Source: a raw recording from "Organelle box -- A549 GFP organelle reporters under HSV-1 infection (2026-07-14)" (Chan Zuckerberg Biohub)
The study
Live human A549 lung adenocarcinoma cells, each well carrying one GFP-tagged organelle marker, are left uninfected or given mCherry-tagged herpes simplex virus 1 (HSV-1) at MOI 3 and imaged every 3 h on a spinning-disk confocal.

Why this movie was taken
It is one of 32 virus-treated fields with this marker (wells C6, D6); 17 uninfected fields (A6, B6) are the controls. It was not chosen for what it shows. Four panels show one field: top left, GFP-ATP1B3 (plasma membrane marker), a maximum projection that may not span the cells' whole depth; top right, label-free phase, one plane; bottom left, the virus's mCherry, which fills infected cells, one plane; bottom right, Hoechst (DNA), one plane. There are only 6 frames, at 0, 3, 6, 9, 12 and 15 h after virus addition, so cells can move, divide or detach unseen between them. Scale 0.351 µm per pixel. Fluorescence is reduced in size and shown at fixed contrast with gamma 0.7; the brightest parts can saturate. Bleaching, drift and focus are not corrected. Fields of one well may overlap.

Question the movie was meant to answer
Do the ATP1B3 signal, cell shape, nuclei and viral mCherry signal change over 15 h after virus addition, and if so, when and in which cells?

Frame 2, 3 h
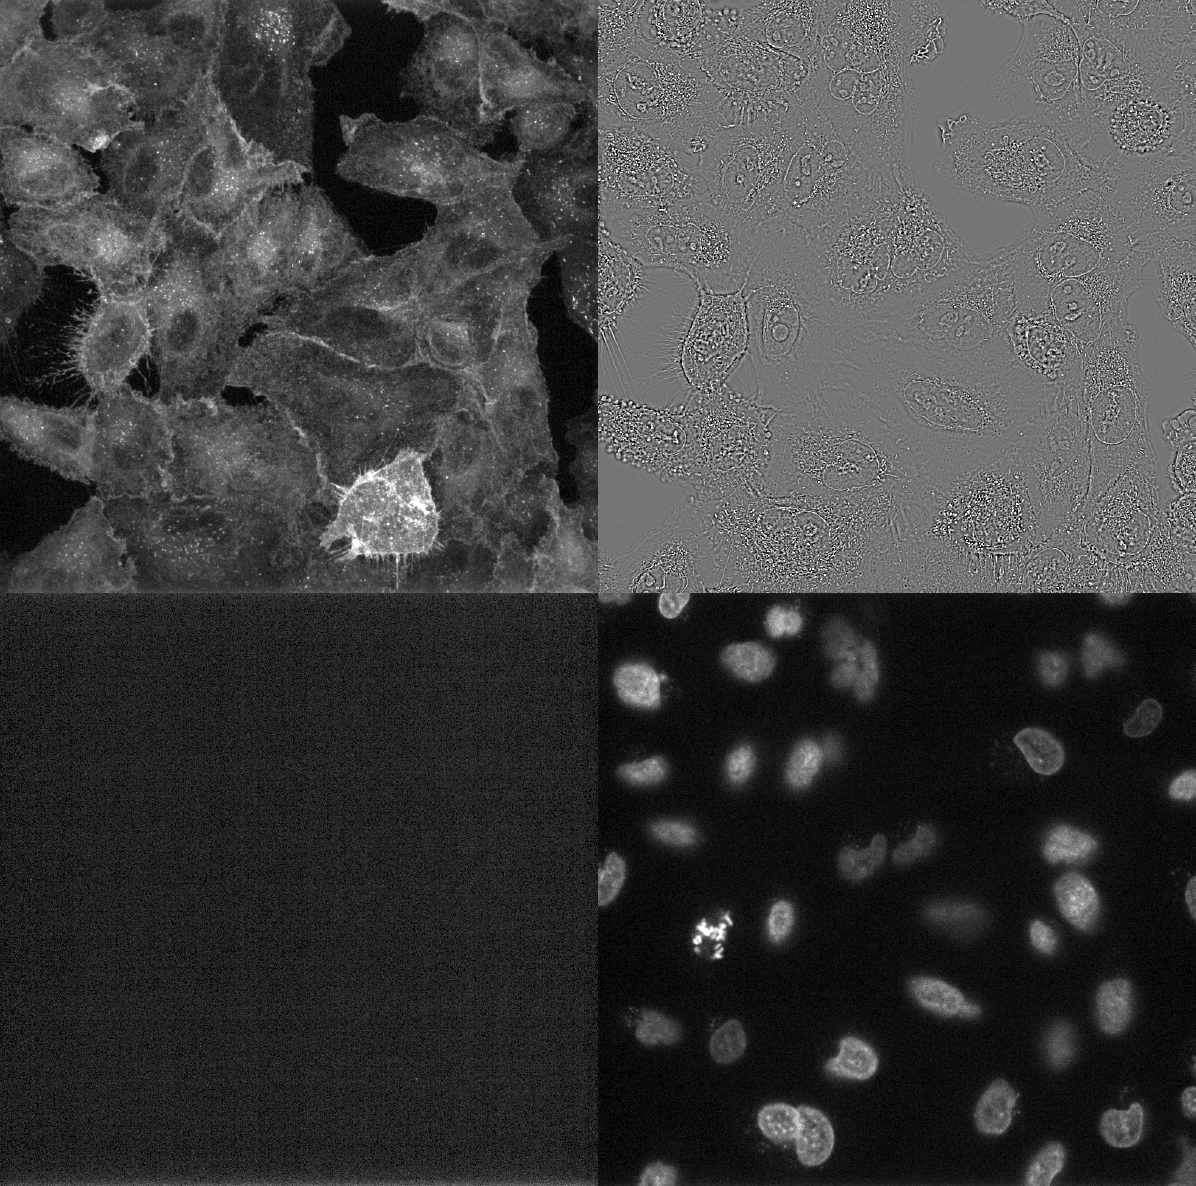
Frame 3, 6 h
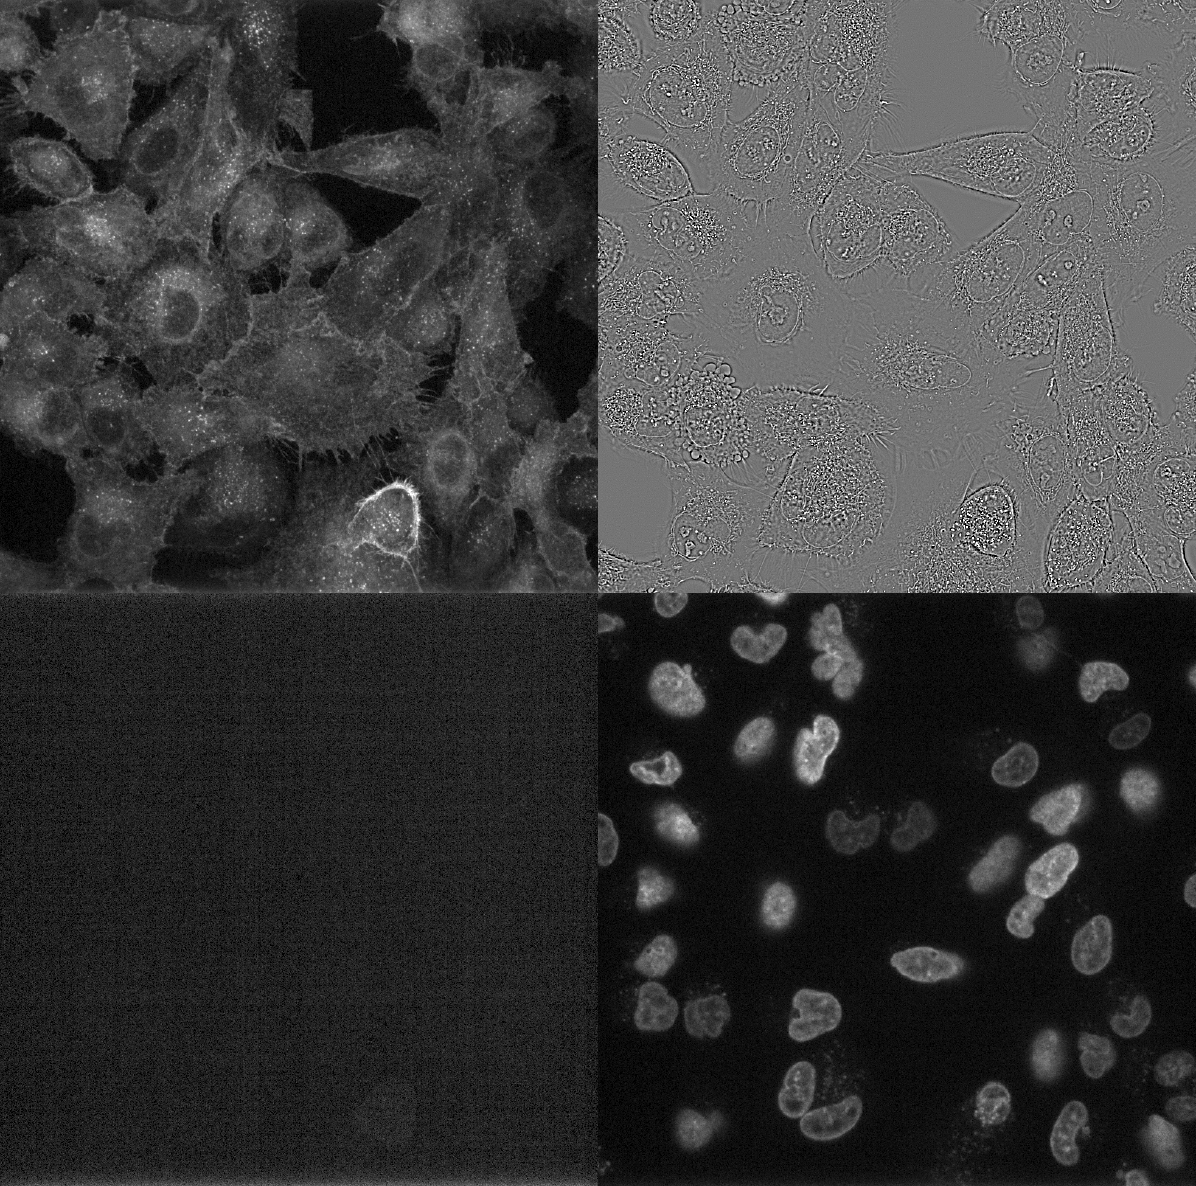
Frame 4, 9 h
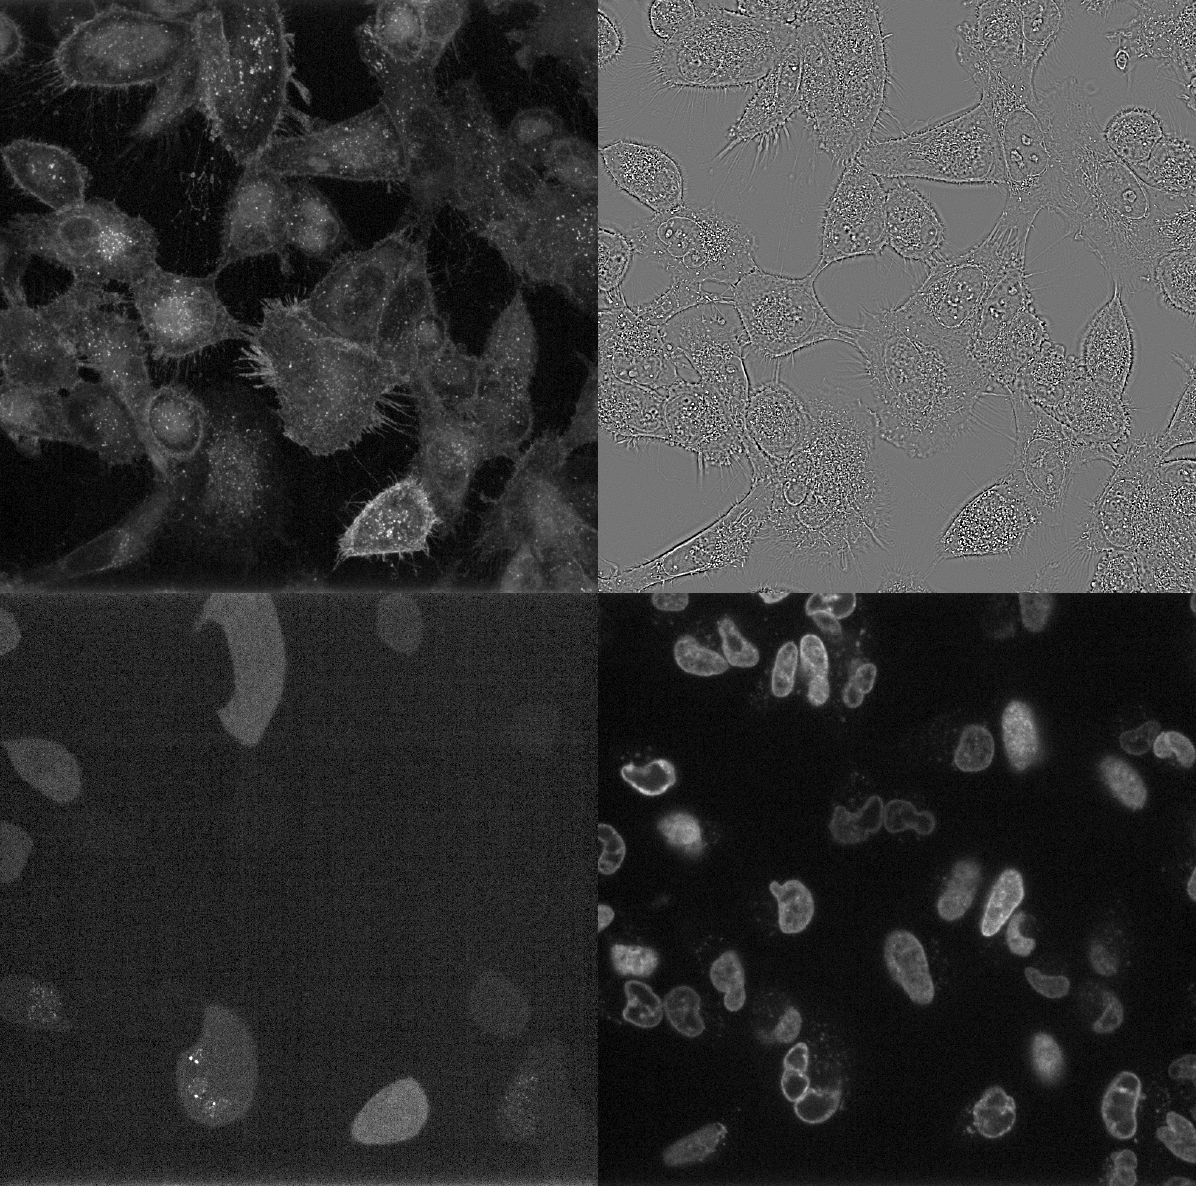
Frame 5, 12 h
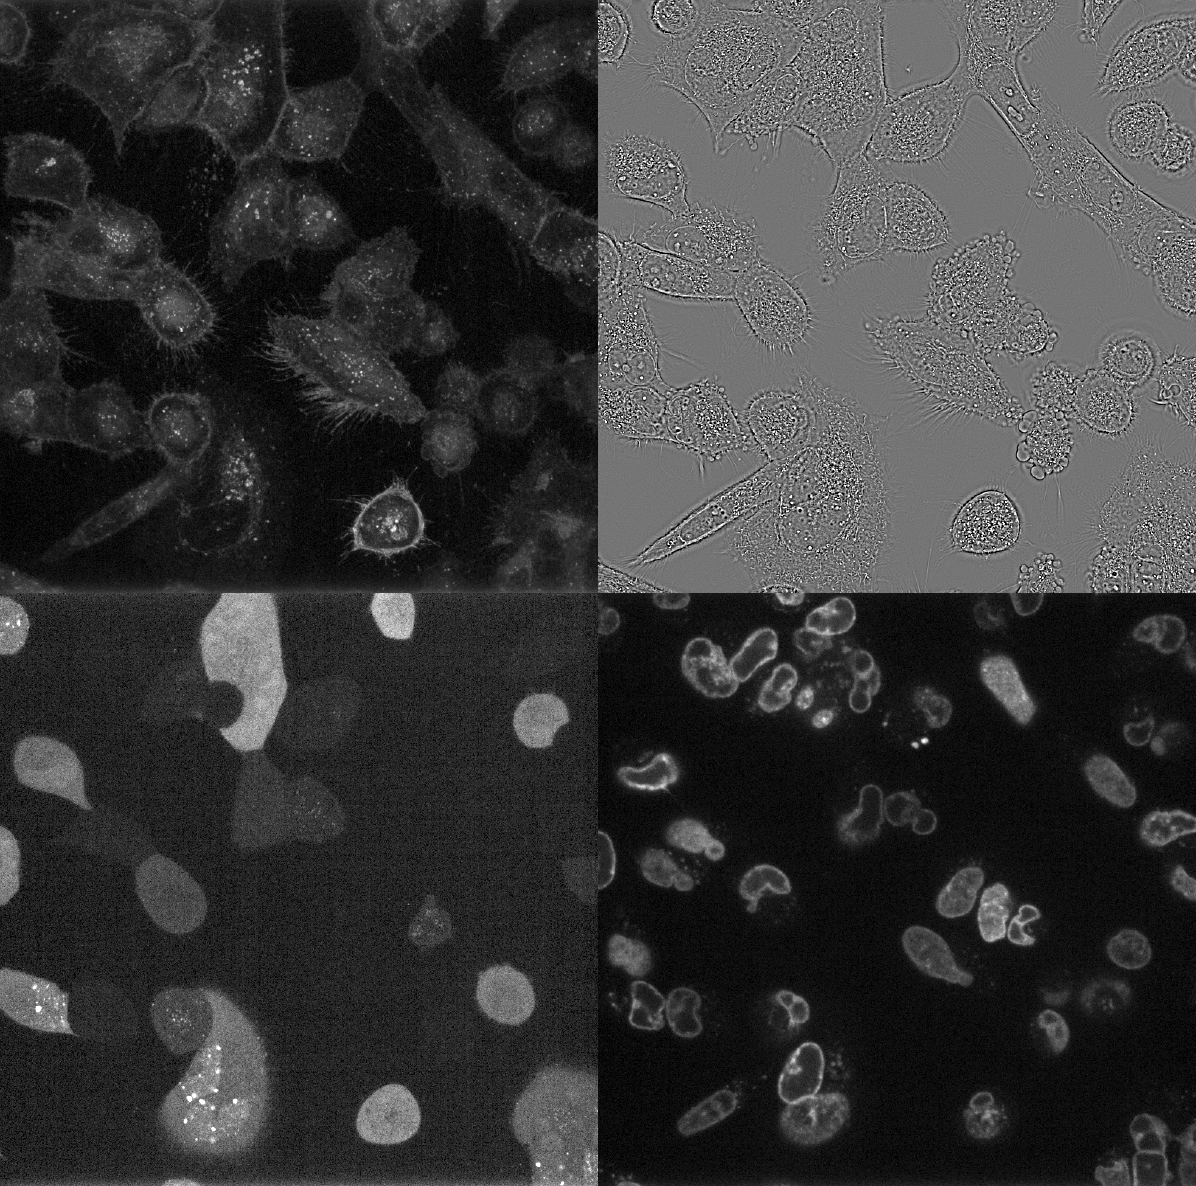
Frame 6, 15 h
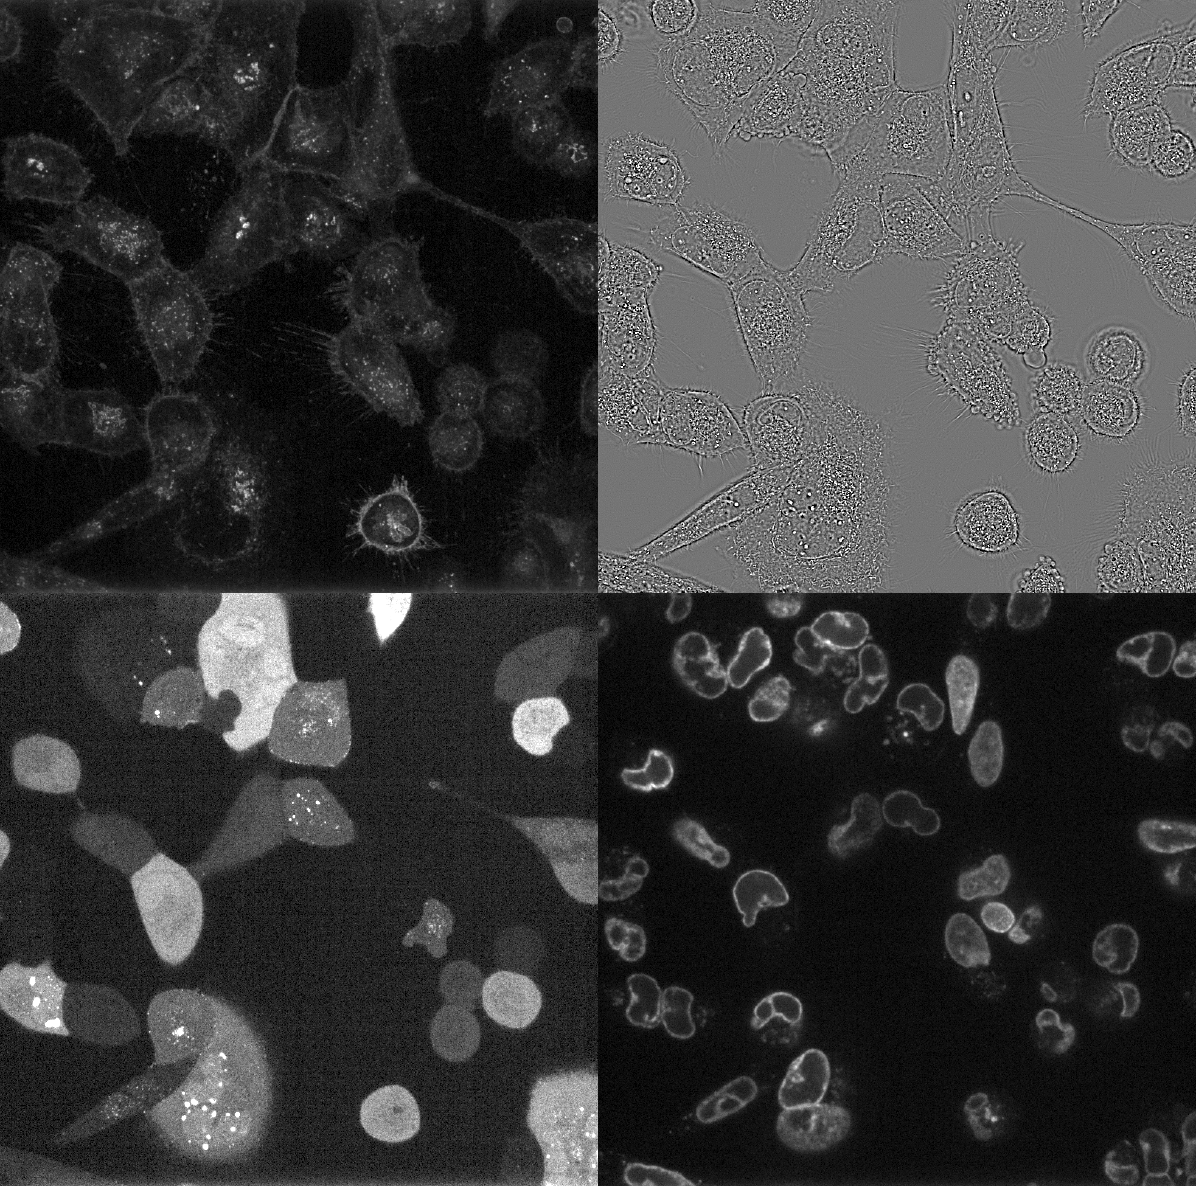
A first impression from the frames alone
Chromatin moves to the nuclear edge before mCherry is detectable. Frames: the central pair looks pale-centred with rims by 6–9 h while its cells are at or near mCherry background. The right-hand cell is rimmed at 12 h with near-background mCherry and is clearly positive at 15 h. Established: HSV-1 replication compartments displace host chromatin. Inference: the rim could serve as a label-free infection call earlier than this reporter, if the reporter is late, slow to mature or weak. The central pair already appears indented at 3 h, so part of its shape may predate infection.

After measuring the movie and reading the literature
One nucleus hollowed out before mCherry showed
In one clear case among 49 tracked herpes-infected nuclei, the DNA was already pushed to the nuclear edge while the virus's red reporter was still at background; in most cells the red signal came first or both appeared between the same two images.

The stronger claim, that chromatin movement generally shows infection before this mCherry does, did not survive. Of 49 tracked nuclei that turned red in four virus fields, 26 had no threshold-level rim yet, 20 gained both within one 3 h interval, and 3 were rimmed first. Two of those 3 already had mCherry at the 99.8th percentile of uninfected nuclei, leaving one at true background. The tests that would identify the cause, a replication-compartment label and z-stacks at short intervals, cannot be run here.

The rim itself is real. It exceeds the control maximum in 112 of 218 nuclei with clear mCherry and in 0 of 493 control nuclei. That maximum set the threshold, but a threshold from one control field was exceeded by 0 of 258 and 1 of 235 nuclei in the other, and by 0 of 240 virus-field nuclei at 0-3 h, few of which were sharp.

Of the named cells, the right nucleus of the central pair is the clean case: at 9 h its rim is 2.35 and its mCherry sits at the 47th control percentile; by 12 h it is clearly red. The left nucleus was already faintly red at 9 h. At 6 h both were in the control range. The right-hand cell is rimmed at 12 h but probably already faint, and is cut by the frame.

The order depends on detection. Rim-first cases are 23 of 53, 8 of 52 or 3 of 49 when both thresholds are set at the 95%, 99% or maximum of controls. Nor does a rim predict well: 3 of 3 linked rimmed negatives turned red, but so did 41 of 89 unrimmed ones, and the AUC in sharp nuclei is 0.61. At the laxer mCherry threshold of 10 it is 11 of 12 versus 39 of 98 (p=0.001), yet those cells can already carry faint reporter. One nucleus at 1.67 apparently lost its rim and stayed negative. My ratio misses half-formed compartments, which biases against rim-first.

Inference: HSV-1 replication compartments displace host chromatin while the reporter accumulates independently enough for the order to vary. The reporter's promoter is not given, so "late" says little about biology.

Nearest known work: live Hoechst/ICP4 imaging shows marginalisation concurrent with compartment enlargement (PMC6832731), and DNA patterns in A549 cells have been used to call infection at 1-3 h by super-resolution (PMC11415298). What remains new is the order against this reporter, with one clean example. Hoechst is a stain, so this is not label-free. Single planes, gamma-compressed 8-bit data and 3 h spacing could hide weak mCherry or the true order.

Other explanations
1. Detection-threshold effect. Rim-first counts run from 3 of 49 to 23 of 53 with threshold choice, and most candidates already carry faint mCherry. Explains most apparent leads (about 75%); it does not explain the 47th-percentile case unless that signal lies out of the single plane.
2. Focus or section change. Sharpness rose 0.14 to 0.19 in virus fields, not in controls (0.14 to 0.15), and rim correlates with sharpness (0.52). Likely cause of many mild rims below about 1.65, including the 6 h look of the pair; unlikely for 2.35 or more (about 5%), as 68 sharp controls reach only 1.64.
3. Nuclear shape that predates infection. Fits the indentation at 3 h, not the centre falling from 0.060 to 0.032 between 6 and 9 h. About 5% as sole cause.
4. Cell death. One rim call (other4, 12 h, y59 x345) is fragmented DNA, discounted.
5. Rim without later reporter (abortive infection). A top-edge nucleus in main is rimmed at 12 and 15 h (2.05, 2.27) with mCherry 0.3 and -0.5, but it is cut by the frame; other4 at 15 h (rim 1.87) has no later frame. Cannot be settled (about 5%).

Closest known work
PMC6832731 (opened, passages), nearest: live Hoechst-stained Vero cells, EYFP-ICP4 HSV-1, 10 min interval; chromatin marginalisation concurrent with one enlarged compartment (after about 4 h in Vero, 7.5 h in B cells). Same stain and process. Differs: immediate-early reporter, in foci by 2 h, so the reporter leads.
PMC8673650 (opened, passages): spinning disk, Hoechst, VP26-mCherry; chromatin profiles from the envelope at 4, 8, 12 h. Separate time points, no per-cell onset order.
PMC11415298 (opened, passages): A549, HSV-1, super-resolution DNA and a neural network call infection at 1 and 3 h. Already makes the point that DNA pattern can report infection early. No reporter; nanoscale imaging.
PMC7948757 (opened, passages): ICP0-eYFP/gC-mCherry staging; which gene drives the colour sets its timing. Passages read do not order Hoechst rims against the reporter.
PMC5378911 (not opened, abstract): marginalised chromatin and channels.
PMC5671993 (not opened, abstract): expression onset can vary by over 3 h between cells.
LEFT AS NEW: only the per-cell order against this particular reporter, with one clean case.

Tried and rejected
NEEDED BUT NOT POSSIBLE HERE: ICP8 or viral DNA label, z-stacks, 15-20 min spacing, all 32 virus fields (4 of 32 virus and 2 of 17 control measured).
NOT DONE: blind visual scoring.
- "Dark hole" measure: only 5 of 218 mCherry-positive nuclei exceeded the control maximum, so dropped (script stopped on a formatting error, rest rerun in 28; a check likewise, rerun in 35).
- Local-background mCherry is unreliable near bright neighbours (values to -6.7), so frame zero was used.
- The rim ratio finds only about half of mCherry-positive nuclei (112 of 218) and misses partial compartments seen by eye. "No rim yet" is therefore an overcount and 3 of 49 a floor at these thresholds.
- Overlap tracking over 3 h loses moving cells and watershed splits lobed nuclei.
- COULD PROCESSING PRODUCE IT? Hoechst and mCherry are single planes, not projections, so a section change can create a mild rim or miss faint signal. Downsizing and 8-bit gamma-0.7 display can hide weak mCherry (pixels clip at 0 in the dark). They would not empty one nucleus while neighbours stay filled. The 6-frame sampling makes 20 of 49 orders unresolvable.

